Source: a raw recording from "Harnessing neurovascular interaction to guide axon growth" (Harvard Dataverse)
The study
The authors grow microvessels from human brain endothelial cells (hCMEC/D3, unlabelled) and GFP-labelled human brain pericytes in a collagen/hyaluronan gel inside a microfluidic device. This recording belongs to the barrier assay; no neurons or axons are described in it.

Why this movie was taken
4-kDa FITC-dextran is perfused through the gel, outside the vessels, with or without thrombin, while several stage positions are imaged. This is one field of a device read from the file name as grown without flow; no thrombin is named. Day 5 per the paper; pump rate and perfusion onset are unrecorded. Live, one confocal plane, grey = 488 nm fluorescence: GFP (bright cells) and dextran (diffuse) share one channel. Regions the dye does not enter would look dark, whether cells or lumens; a lumen need not be present. 72 frames, 60 s apart: frames 1-60 = 0-59.0 min, then a pause, frames 61-72 = 65.3-76.4 min. 0.82 µm/pixel (field about 630 µm). Smoothed, shrunk, fixed contrast, gamma 0.7. Not registered: gel or focus drift can move cells or take them out of the plane. Abrupt view changes or horizontal seams are artefacts.

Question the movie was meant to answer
How does dextran fluorescence change over time in the gel and inside any vessel lumens without thrombin?

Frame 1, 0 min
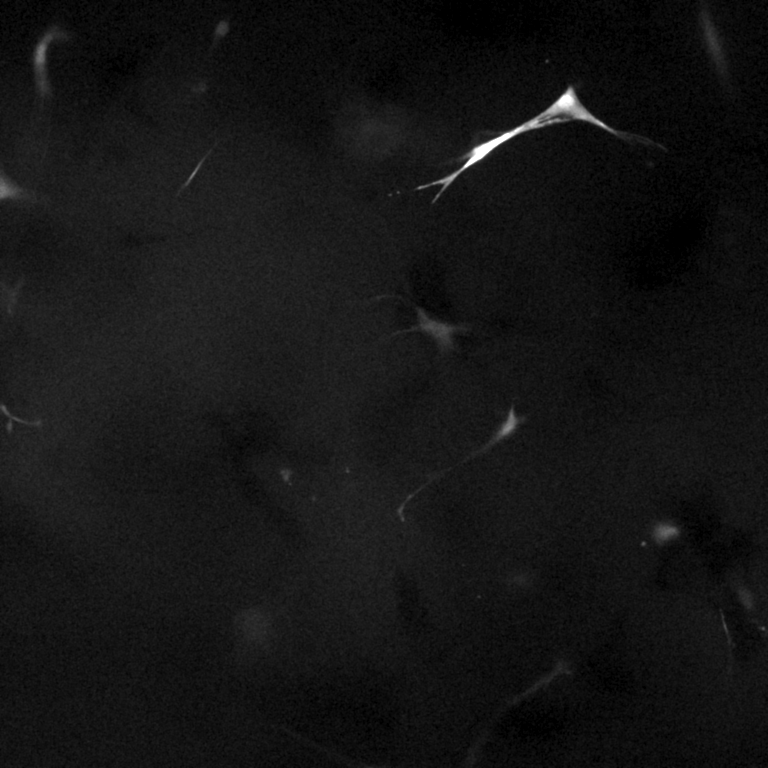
Human brain endothelial cells and pericytes share this collagen/hyaluronan gel, where endothelial cells can assemble into tubes and pericytes can settle against their outer walls. In brain capillaries, tight junctions between endothelial cells restrict passage of even small solutes, and pericytes help maintain that seal. The assay tests the barrier from outside in: 4-kDa dextran is small enough to move readily through a hydrated gel, so it should fill the matrix, while an intact endothelium should delay its entry into any closed lumen. Without thrombin, which in other endothelia contracts the cells and opens their junctions, this field reports baseline permeability.

At the start, the gel holds little detectable dextran; its faint, uneven glow could be early dye, autofluorescence or out-of-focus GFP. The GFP-labelled pericytes are sparse and well spread, with angular bodies and long, thin, sometimes forked processes, as expected of cells gripping a fibrous matrix. Dimmer, blurred ones probably lie partly outside the plane. The unlabelled endothelium cannot be seen directly. Vague dark patches, beside the central star-shaped pericyte and in the gel to either side, may be endothelial cells or lumens, but with so little dye around them, exclusion cannot yet be judged.

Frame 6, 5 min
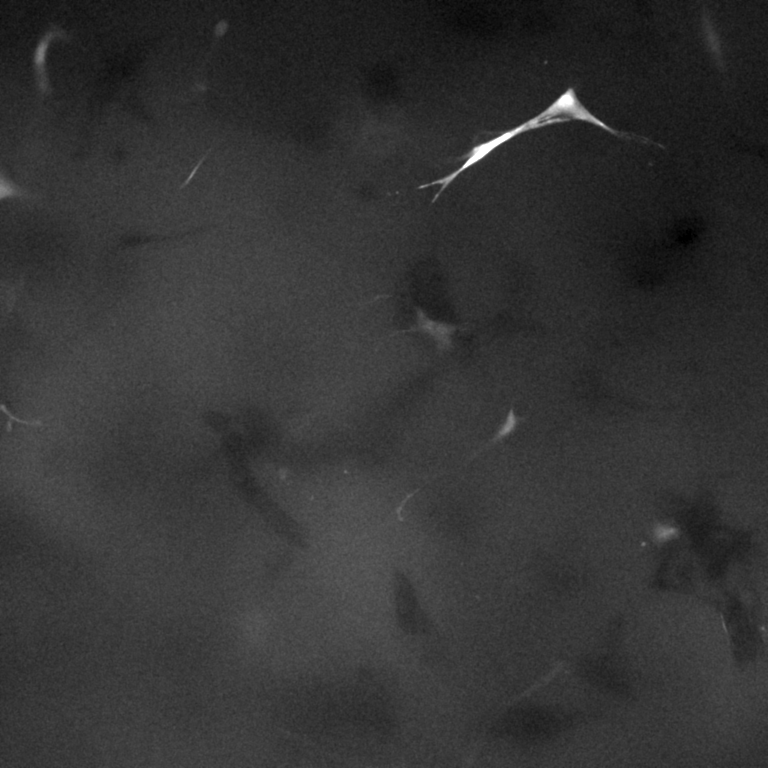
The dextran is now filling the matrix: gel fluorescence climbs minute by minute, most strongly through the middle and lower left, while the upper right lags at about a third of the central level. That suits a small tracer spreading through hydrated gel by diffusion, probably with some perfusion flow, though uneven illumination could add to the gradient.

The rising dye reveals what it enters slowly. The vague patches have become clear exclusion zones: a branched band roughly 130 µm long left of centre, a faint extension from it toward the star-shaped pericyte, a small spindle below, and a cluster near the right edge. The elongated, branching shapes suggest endothelial cords or tubes, but cell bodies would exclude dextran just as sealed lumens do. The zones brighten as well, to roughly 55–70% of the adjacent gel. Such an early share fits dye above and below the plane, so it does not yet show leakage.

Pericytes hold their positions beside several of these zones, consistent with vessel association. Their finest processes fade mainly as the background rises, so retraction need not be involved.

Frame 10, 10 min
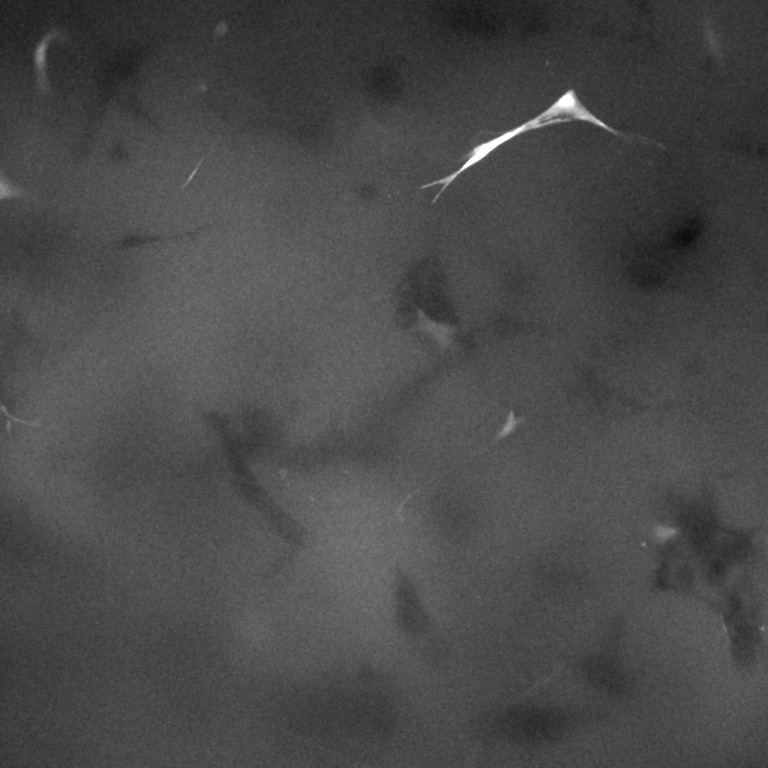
The dextran keeps loading the matrix, and gel fluorescence rises by more than half within a few minutes. The excluded regions brighten in similar proportion, or slightly faster: the branched band goes from about 69% to 73% of the adjacent gel and the right-hand cluster from about 55% to 60%. The absolute gap therefore widens and the shadows look sharper, without any loss of access to the zones. A delay of about half a minute behind the gel would explain this, as expected if dye is reaching depths above and below the cells. The upper right is brightening too but remains behind, so the tracer has not yet equilibrated with its source.

The extension noted earlier now reads as a soft, nearly continuous band linking the branched zone to the star-shaped pericyte. It is probably an endothelial cord or tube running partly out of the plane, with the pericyte near its end. The zone against that pericyte has a sharp edge and mottled interior, with small rounded paler areas along one side. This texture would suit cell bodies with vacuoles or folds better than one clear lumen, though dye overlying it could contribute. Paler pockets in the right-hand cluster may be matrix enclosed between cells.

No zone fills abruptly, and outlines and pericytes stay put, giving no sign of contraction or barrier opening.

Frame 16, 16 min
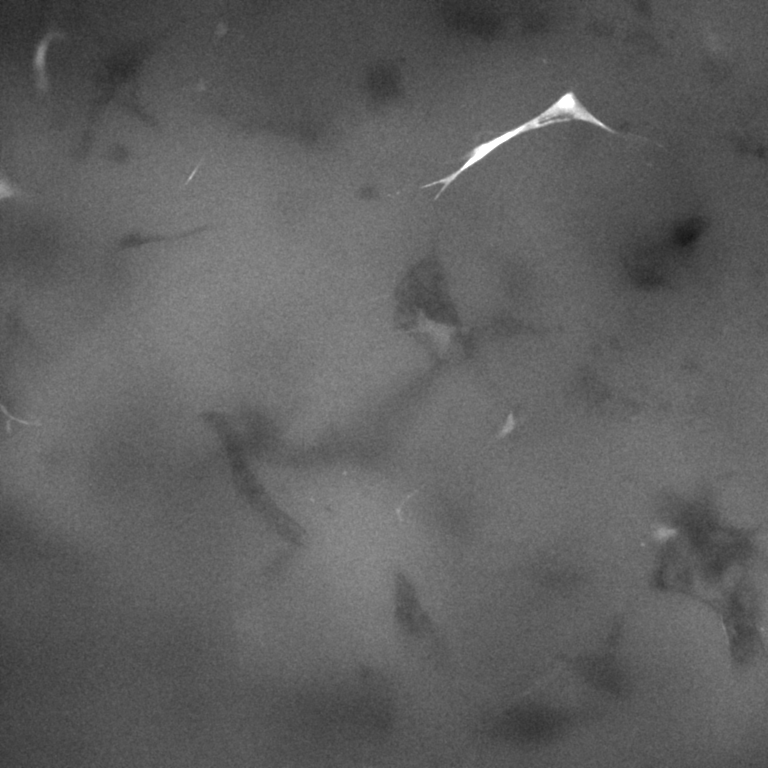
The dextran is still loading the gel, and the upper right is catching up, from about half to about two-thirds of the central level. At the diffusivity expected for 4-kDa dextran, crossing a field this wide takes roughly half an hour, so gradual evening-out fits, with or without slow perfusion. The far lower-left corner looks dim, yet it was among the first regions to gain dye and is now rising more slowly than the rest. It is therefore not the last place to be reached. Dye probably enters from that side, and something else keeps the corner's signal low.

Brighter matrix now outlines more unlabelled cells: the upper-left patch resolves into a body with thin, splayed processes, and the slender spindle below it shows a long tail. These look like individual cells, probably endothelial, rather than lumens.

The branched band and its link toward the star-shaped pericyte remain darker than the gel. Freely accessible space this narrow should equilibrate within seconds, so they are either cell-filled or enclosed by a restrictive wall. The small pericyte right of centre loses GFP signal of its own, as well as contrast against the rising background. Slight focus drift or bleaching could cause this; the other pericytes hold position.

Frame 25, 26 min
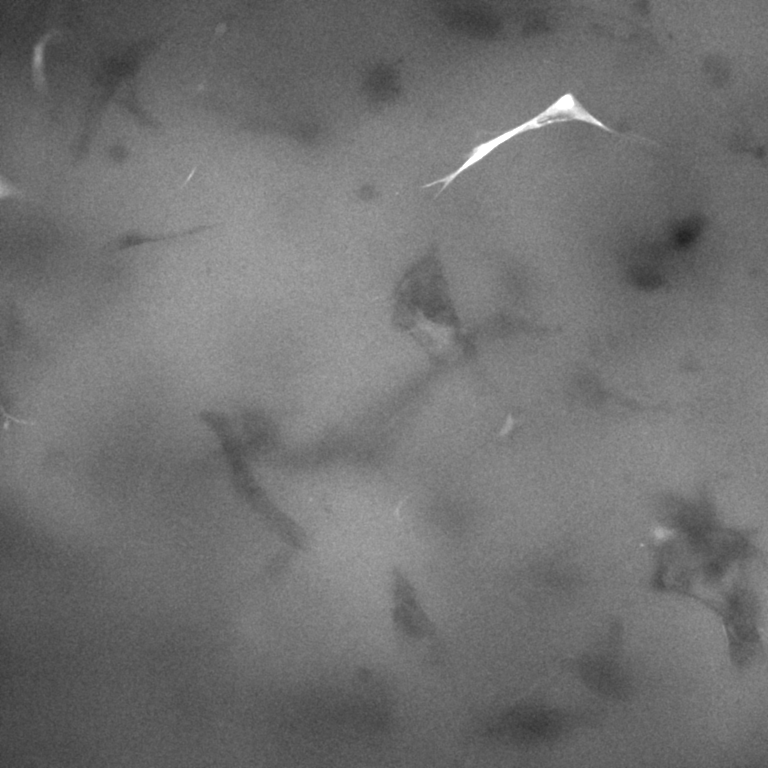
The dextran continues to load the matrix, which gains about 30% over this interval. The upper right has risen to nearly four-fifths of the central level, closer but not yet level. The lower-left corner gains only about a tenth and stays dimmer behind the same diagonal boundary. A late diffusion front should be gaining fastest there, so a fixed cause is more likely, such as uneven illumination or a large dye-excluding structure outside the plane.

The branched band and its link to the star-shaped pericyte brighten in step with the gel, holding near 76% and 71% of it. This is what out-of-plane dye over an excluding structure would give; progressive leakage should erode the contrast. A slow leak cannot yet be ruled out, nor can solid cell cords be told from sealed lumens.

Brighter matrix reveals more unlabelled, probably endothelial, processes, including a tapering arm beside the star-shaped pericyte and a thin tail farther right. The large pericyte keeps its overall shape, though one prong of its forked end dims, while the weaker GFP signals fade further, perhaps with slight focus drift.

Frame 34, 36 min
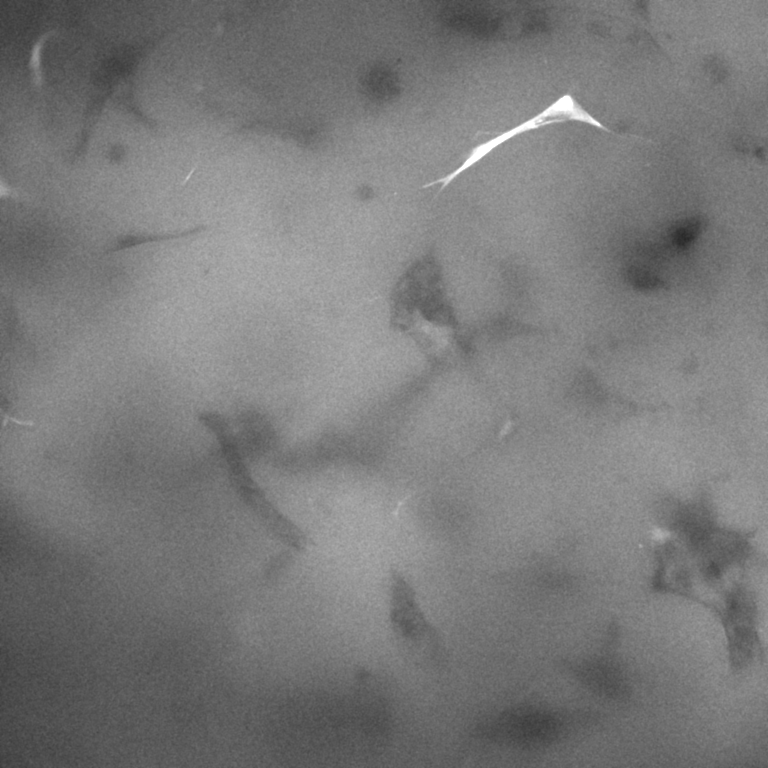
The dextran is still loading the matrix, but more slowly: gel fluorescence gains about 11% here, against about 30% in the preceding interval, and about 20% in the upper right. That slowing is expected as a small tracer approaches balance with its supply. The lower-left corner gains only a few per cent, so it is already close to its own steady level and its dimness has a fixed cause.

The branched band, its link and the right-hand cluster remain darker than the gel by almost the same fraction as before, with no abrupt filling. With loading this slow, a substantial leak should now stand out as catch-up, so rapid entry looks unlikely; very slow entry, or solid cells with no lumen, remain possible. The two-lobed body below the large pericyte stays darkest, near half the gel level, with a diffuse halo. It probably extends well above or below the plane, leaving less dye to blur over it, though an opaque cell clump could look similar.

The large pericyte holds its bent shape. The GFP-positive hook below centre is the far tip of the small pericyte's long process, whose middle stretch is now hidden. The tip stays visible while that cell's body fades, which suggests a tilt through a slightly shifting focal plane more than growth and retraction.

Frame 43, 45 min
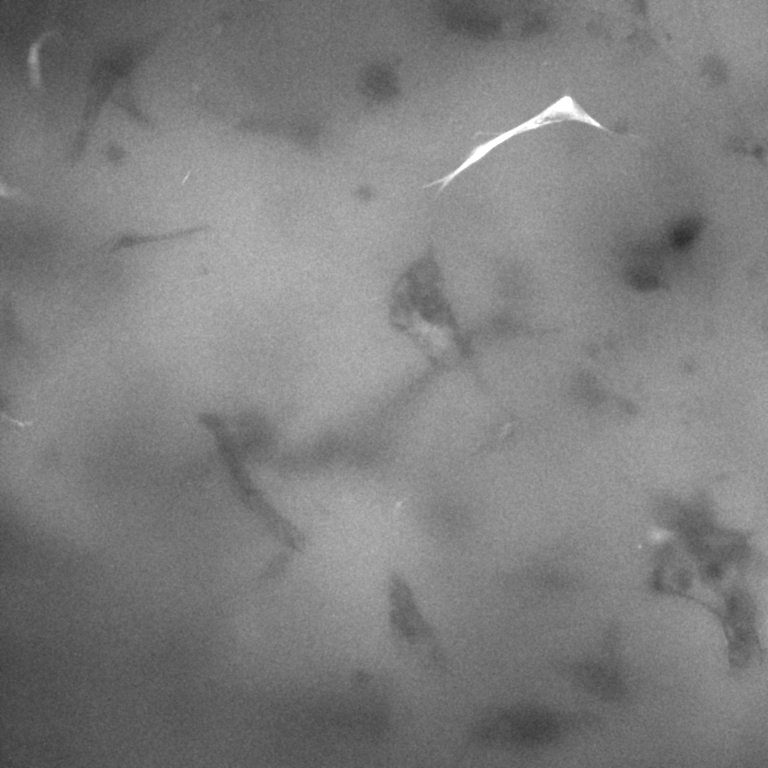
The matrix is nearing balance with its dextran supply but has not reached it: gel fluorescence gains a further 6% here, and about 10% in the upper right. With the outside changing this slowly, any leak into the excluded zones should show as lost contrast. Yet the branched band, its link, the right-hand cluster and the two-lobed body keep their fraction of the gel level within about 1%.

That persistence is informative. A lumen about 20 µm wide, behind a wall with permeability of 10⁻⁶ cm/s, would largely fill within tens of minutes. In other work hCMEC/D3 monolayers form only moderately restrictive barriers [PMC7449095], and one microfluidic model reported 15 × 10⁻⁶ cm/s for a larger, 10-kDa dextran [PMC6584314]. Either these walls are unusually tight or, more probably, much of each shadow is cell body rather than open lumen; a single plane cannot decide.

The large pericyte shows no clear contraction, though the lower prong of its fork is almost lost. The GFP-positive tip of the small pericyte's process has shrunk to a short spot, undoing its apparent lengthening, while other fine endings fade or sharpen, supporting slight focus drift over growth and retraction.

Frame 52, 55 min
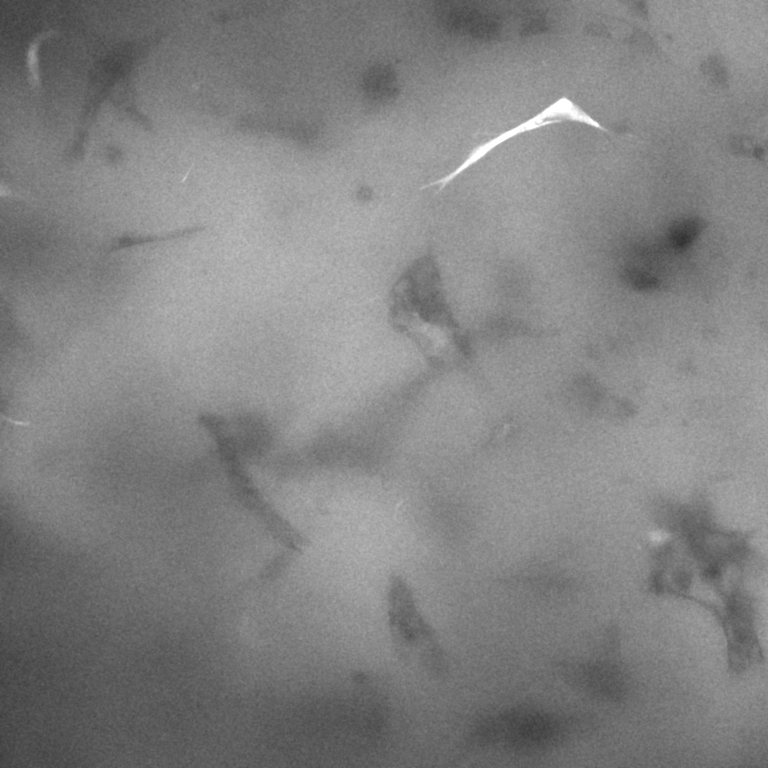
The dextran still creeps upward in the matrix: gel fluorescence gains another 5–6% here, about 0.5 grey levels a minute against four or more at the start. Supply therefore still slightly exceeds loss, mainly toward the upper right, while the lower-left corner is essentially level.

The branched band, its link, the right-hand cluster and the two-lobed body still do not catch up with the gel. Their share of the gel level has moved by only about one percentage point since the 26-min view, which leaves room for filling less than about a tenth of the excluded signal. If any were an open lumen about 20 µm wide, that would require a wall permeability of only a few times 10⁻⁸ cm/s, far tighter than hCMEC/D3 layers usually achieve for small dextrans. Cell-filled cords therefore remain the likelier reading, although out-of-plane dye prevents a true dye level from being measured inside them.

The large pericyte keeps its bent, spread shape, so I see no contraction. The GFP-positive tip of the small pericyte's process weakens but remains as a short hook, while a small rounded body in the upper middle and cells near the right edge gain sharper rims; slight focus drift explains both.

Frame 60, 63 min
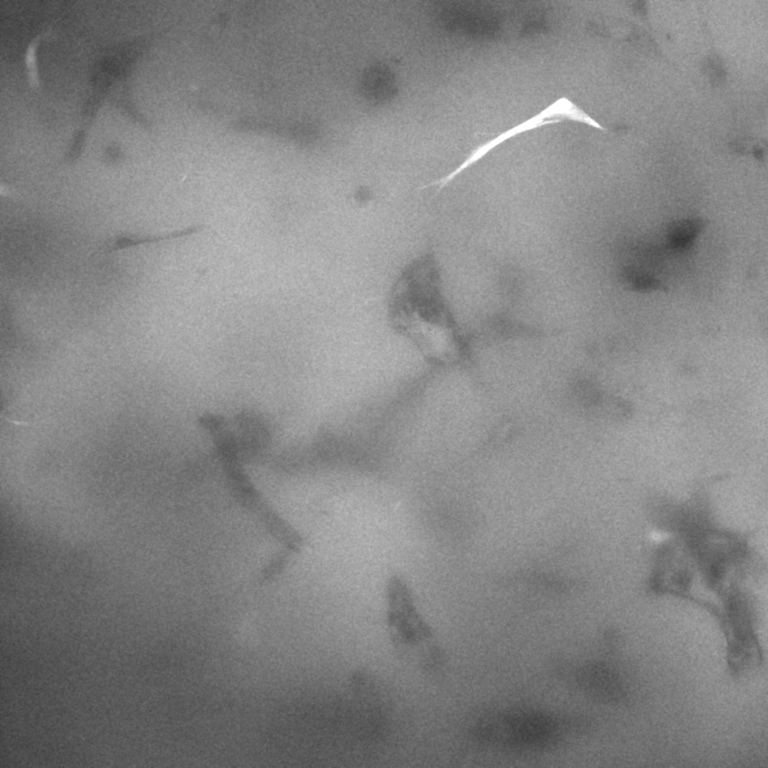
The dextran is now close to balance with the matrix: gel fluorescence gains only about 2% here, still mainly toward the upper right. The branched band, its link, the right-hand cluster and the two-lobed body stay darker than the gel by an unchanged fraction after nearly an hour of imaging. That adds support for cell-filled cords; a small, very tight lumen remains possible.

The rims and inner edges of the right-hand cluster look slightly crisper, showing thin arms around paler pockets that are probably enclosed matrix. Meanwhile the thin GFP-positive fibre in the upper left nearly disappears and the tip of the small pericyte's process fades.

Cells have been creeping in a graded way: since the 5-min view those at the upper left have moved outward by about 6–7 µm, the central zone by about 3 µm, and the large pericyte by under 2 µm. A smooth gradient across unconnected cells suggests that the gel itself is slowly stretching, perhaps by swelling or under perfusion pressure, with focus drift added; independent migration would not be so ordered. The large pericyte keeps its bent shape, with no sign of contraction.

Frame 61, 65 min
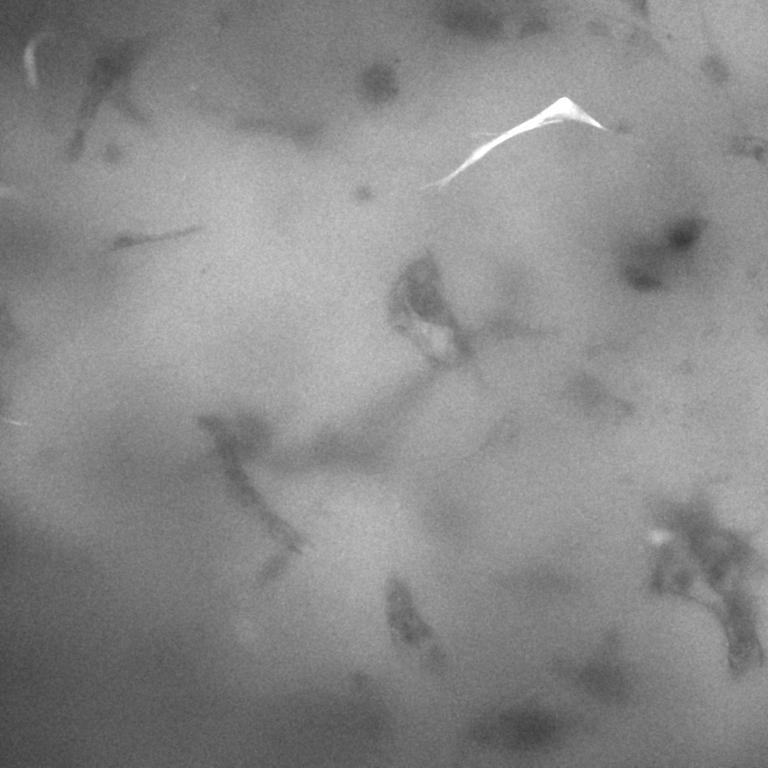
The matrix has gained about 5% more dextran signal across the recording pause, more than the preceding slow rise would predict over six minutes. Supply may have continued or briefly increased, or fresh dye may have replaced bleached dye while the laser was off; this frame cannot separate these. The rise is larger in the upper right and small in the lower-left corner. The excluded zones keep their place: the branched band, its link, the right-hand cluster and the two-lobed body rise only in proportion to the gel, so the pause reveals no hidden filling.

Inside the central zone, a smooth oval dark region now has a sharper curved edge against a paler pocket. The pocket lies where the body of the star-shaped pericyte stood out at the start, so its brightness is probably remaining pericyte GFP, and the dark oval is probably a cell body pressed against it. The long arm of the branched band looks thinner with a frayed end, and a fine, probably endothelial, process emerges right of centre. Because other endings fade at the same time, a small focal shift explains this better than cell remodelling. The large pericyte shows no contraction.

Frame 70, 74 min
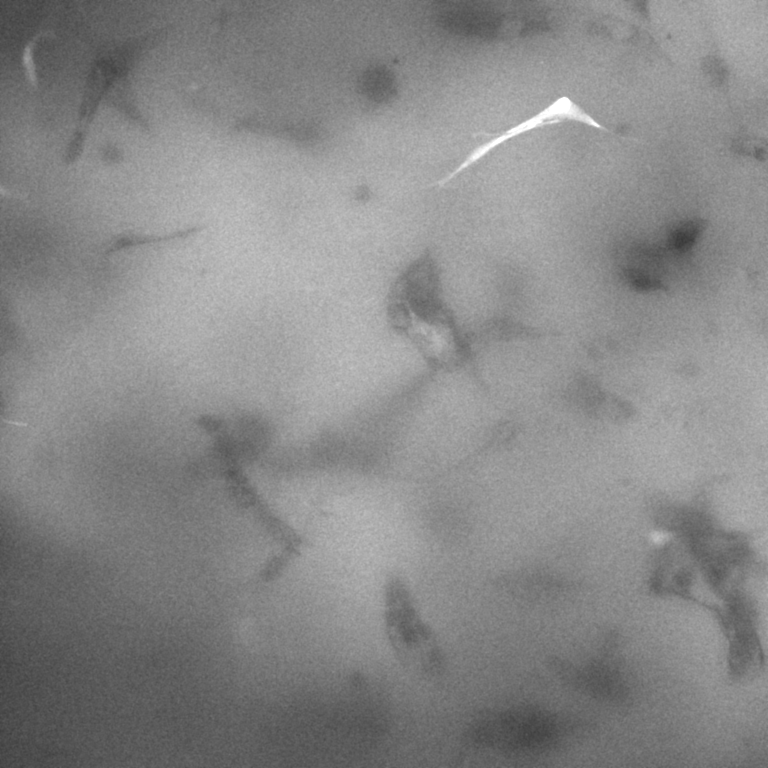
The matrix now holds level with its dextran supply, falling by only about 1% over nine minutes, and the barrier picture does not change: the branched band, its link, the right-hand cluster and the two-lobed body still show no catch-up with the gel. This extends the exclusion to well over an hour, but adds no new way to tell cell-filled cords from very tight lumens.

Inside the central zone, the pale pocket now shows fine bright streaks. It is only about 5% brighter than expected for the gel at that point, and no brighter than the well-loaded gel to its left. Freely entering dextran alone should not exceed the matrix level, so a little remaining GFP from the star-shaped pericyte, probably pressed against unlabelled cells, is the simplest reading. Dye bound or taken up there could look similar.

The upper-left cell's splayed processes sharpen while the spindle below centre softens, so slight focus drift continues. The large pericyte keeps its bent outline, but its lower arm dims and the fork at its end is no longer resolved. Its corner and upper arm do not move inward, so leaving the focal plane is more likely than contraction.

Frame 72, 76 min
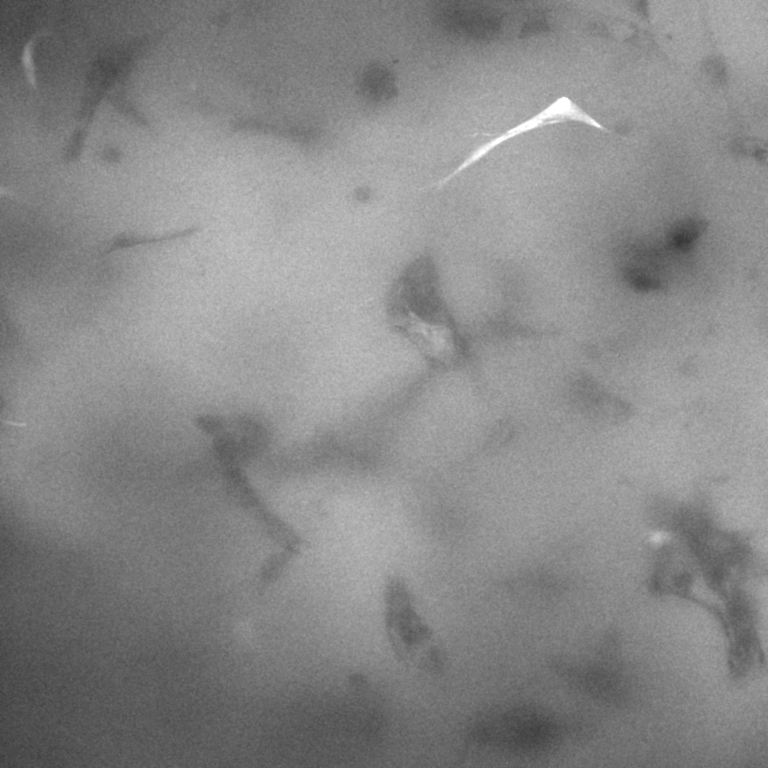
The system has not visibly changed in these last two minutes: the matrix stays in balance with its dextran supply, and the branched band, its link, the right-hand cluster and the two-lobed body still exclude dye relative to the gel.

The unlabelled cells show only focus-like changes. The upper-left cell's processes soften again, reversing their recent sharpening, and the fine process right of centre and the frayed end of the long arm blur too. Meanwhile the spindle below centre shows a clearer pale pocket near its lower end. The streaked central pocket persists, still consistent with residual pericyte GFP. The large pericyte keeps its bent corner, while its lower arm stays dim, so I see no clear contraction.

Overall, without thrombin, this field shows gel loading that is fastest in the first quarter-hour, slows progressively through the hour, and levels off only after the recording pause. The dark zones settle at a fixed fraction of the gel level within about 20 minutes and never fill further. Because cell bodies probably account for much of that exclusion, the field shows no clear leak but cannot prove that sealed lumens are present.

